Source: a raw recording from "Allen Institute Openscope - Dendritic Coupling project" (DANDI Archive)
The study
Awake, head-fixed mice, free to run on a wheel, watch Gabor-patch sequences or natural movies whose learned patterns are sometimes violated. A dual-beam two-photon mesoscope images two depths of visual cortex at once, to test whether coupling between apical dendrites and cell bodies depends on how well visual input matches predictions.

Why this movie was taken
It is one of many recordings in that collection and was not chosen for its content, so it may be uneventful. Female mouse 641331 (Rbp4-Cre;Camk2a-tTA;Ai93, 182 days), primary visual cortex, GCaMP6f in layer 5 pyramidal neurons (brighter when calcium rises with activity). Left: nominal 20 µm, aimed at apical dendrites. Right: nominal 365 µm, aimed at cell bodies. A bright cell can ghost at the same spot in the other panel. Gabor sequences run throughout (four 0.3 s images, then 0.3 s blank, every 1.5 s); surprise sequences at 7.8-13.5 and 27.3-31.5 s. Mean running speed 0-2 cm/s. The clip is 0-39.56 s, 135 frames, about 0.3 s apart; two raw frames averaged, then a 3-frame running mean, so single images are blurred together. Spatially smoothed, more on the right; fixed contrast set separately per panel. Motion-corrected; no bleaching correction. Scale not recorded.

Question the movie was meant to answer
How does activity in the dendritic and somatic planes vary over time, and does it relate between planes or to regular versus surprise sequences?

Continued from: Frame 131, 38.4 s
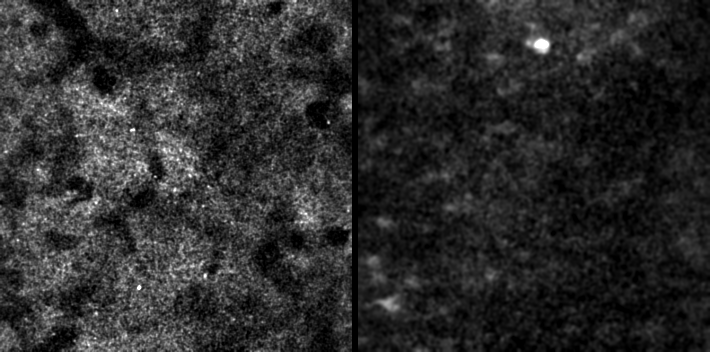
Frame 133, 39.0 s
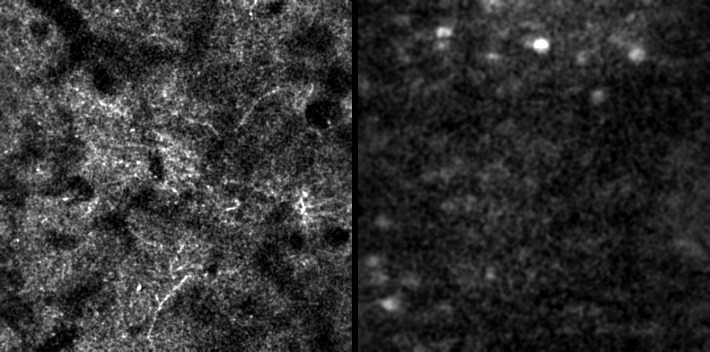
Thin layer 5 dendrites and several somata brighten together, a joint event in both planes like the one around 13.3 s. Superficially, an oblique branched process in the lower centre, faint at 38.7 s, becomes sharp by 39.0 s. So do a curved process near the right-hand void and a star-like cluster, perhaps a tuft branch point, where there was only diffuse glow at 38.4 s. In the somatic plane, cells on both sides of the persistent upper neuron strengthen, mostly by 39.0 s, and the dendrites and these somata take their first large step within the same 0.3 s. The tapered lower-left source rises slightly earlier and is already fading.

Widespread calcium entry, from shared input or arousal, explains this best. A depth shift is unlikely, because many processes brighten and almost nothing darkens, the brightest punctum keeps its strength, and the planes stay aligned. The upper neuron is still saturated, with its spot shrinking slightly. The ring-shaped neuron is silent, and its upper-left process brightens only weakly, so a different set of cells takes part this time.

The steep rise comes during or just after the fourth image of a regular sequence, so surprise is not required, and the mouse is still. No process traces to a brightening soma, so which dendrite belongs to which cell remains open.

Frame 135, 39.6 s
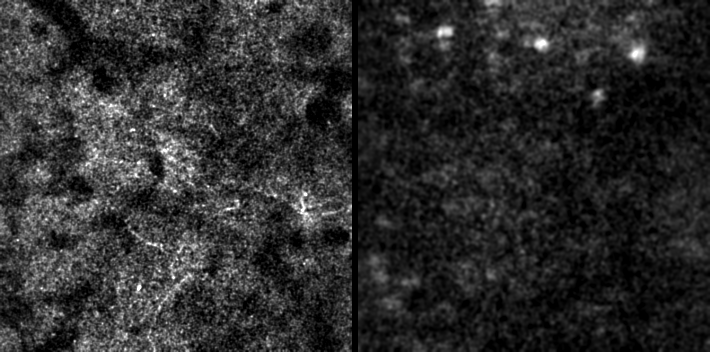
Layer 5 activity shifts from the persistent upper neuron to a cell on its right as the clip ends. The upper neuron's saturated area shrinks through 39.6 s, suggesting that its long burst is easing. The right-hand soma climbs from moderate at 39.0 s to near saturation by 39.6 s, one at the upper left also stays bright, and the lower-left source falls to near background. These opposite changes show separate firing. The cell below the right-hand soma brightens too; it is the one that joined the ring-shaped neuron near 8.0 and 13.3 s and fired alone near 23.0 s.

Superficially, the oblique process and the curved one near the right-hand void are brightest at 39.0-39.3 s and weaken by 39.6 s without vanishing. The star-like cluster persists, and a thin process in the lower centre sharpens. Brief dendritic calcium entry explains this better than refocusing, though the final frame is less averaged and noisier. The dendrites start to decay while the right-hand soma is still rising. That does not rule out coupling, because the process linked to the ring-shaped neuron also faded before its soma, but one event cannot assign these branches.

Across the clip, no repeatable surprise response is visible. One candidate tuft-soma pair is: the upper-left process lit at all three strong bursts of the ring-shaped neuron and was otherwise dim.

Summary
Layer 5 pyramidal neurons combine input near the soma with input to a distant apical tuft, and GCaMP6f reports calcium from spikes or dendritic events. Here a few somata took turns firing bursts against a quiet background. The clearest cell, just below the persistently bright upper neuron, burst from about 6.5, 13.3 and 18.0 s; the "main" and "ring-shaped" neurons of my notes are the same cell, at the same spot each time. Each burst decayed over a second or more, consistent with calcium clearance. Others fired between, including a lower-left cell near 9.2 s, a pair near 10.3 s and a lower-edge cell near 11.5 s. From about 21 to 29 s only weaker, brief bursts occurred. The upper neuron never vanished and burst near 12.7, 17.1 and 35.7 s, the last lasting beyond 38.4 s. Superficial dendrites gave brief calcium transients: single thin processes (7.4-8.3, 8.6, 18.3, 20.7 s) and two widespread events (13.0-14.2 s and from 38.7 s), each joined by several somata. These were brightenings in a stable, aligned mesh, so a depth shift is not the likely cause.

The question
The movie answers partly. Somatic activity clearly varies, with sparse bursts and a lull. The planes relate in two ways. One process beside the upper-left vessel lit at all three strong bursts of the ring-shaped neuron, its main rises within about 0.3 s of the soma's, and was otherwise dim; it is probably a piece of that cell's tuft, though untraced. It stayed dark during the soma's weaker early climb (6.5-7.1 s), as expected if only strong firing fills the tuft (PMC6974354). The average brightness of the two planes also moves together (correlation 0.9), but crosstalk, scattered light, laser power or blood flow could add to that, so it says little about coupling in single cells.

No consistent relation to surprise is visible. In the first block a different cell began firing around or soon after the fourth image of each surprise sequence (about 9.2, 10.0-10.6, 11.5-12.1 and 13.3-13.9 s), and the largest joint event followed the last. But bursts and the second joint event (38.7-39.3 s) also came late in regular sequences, the second block's first violation (28.2 s) brought no obvious response, and the mean change after unexpected images was no clearer than after regular ones. Average brightness tended to peak near the end of each sequence, surprise or not, which suggests weak drive by the Gabors. Few sequences, averaging, clipping and slow running (2 cm/s on average) around the 13 s event prevent a firm negative.

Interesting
1. The upper-left process and the ring-shaped soma rise together three times, and the process fades first each time. Either faster dendritic clearance or loss of spike invasion as firing slows could explain this, exaggerated by clipping of the soma. Confidence that they are linked is moderate to high; that they are one cell, moderate. Another soma shared two of the three events but not 18.3 s, and fired alone at 23.0 s with the process dark. Test with unclipped whole-session traces and volumetric tracing.

2. Two widespread dendritic events (13.3 and 39.0 s) came with several somata, around the fourth image of one surprise and one regular sequence. Shared feedback, arousal or small movements could drive them. Confidence in real calcium is high, in the cause low. Compare with pupil size, running and grey-screen periods.

3. The upper neuron fluctuates over seconds and stays saturated for nearly two sequences (35.7-38.4 s) with no visible dendritic partner. Its tuft may lie out of view, or its firing may not fill the tuft. I am confident of the slow signal, not its cause. It burst shortly before the ring-shaped neuron twice but not at 6.5 or 35.7 s, so a fixed order is unlikely. Record its spikes and image intermediate depths along its trunk.

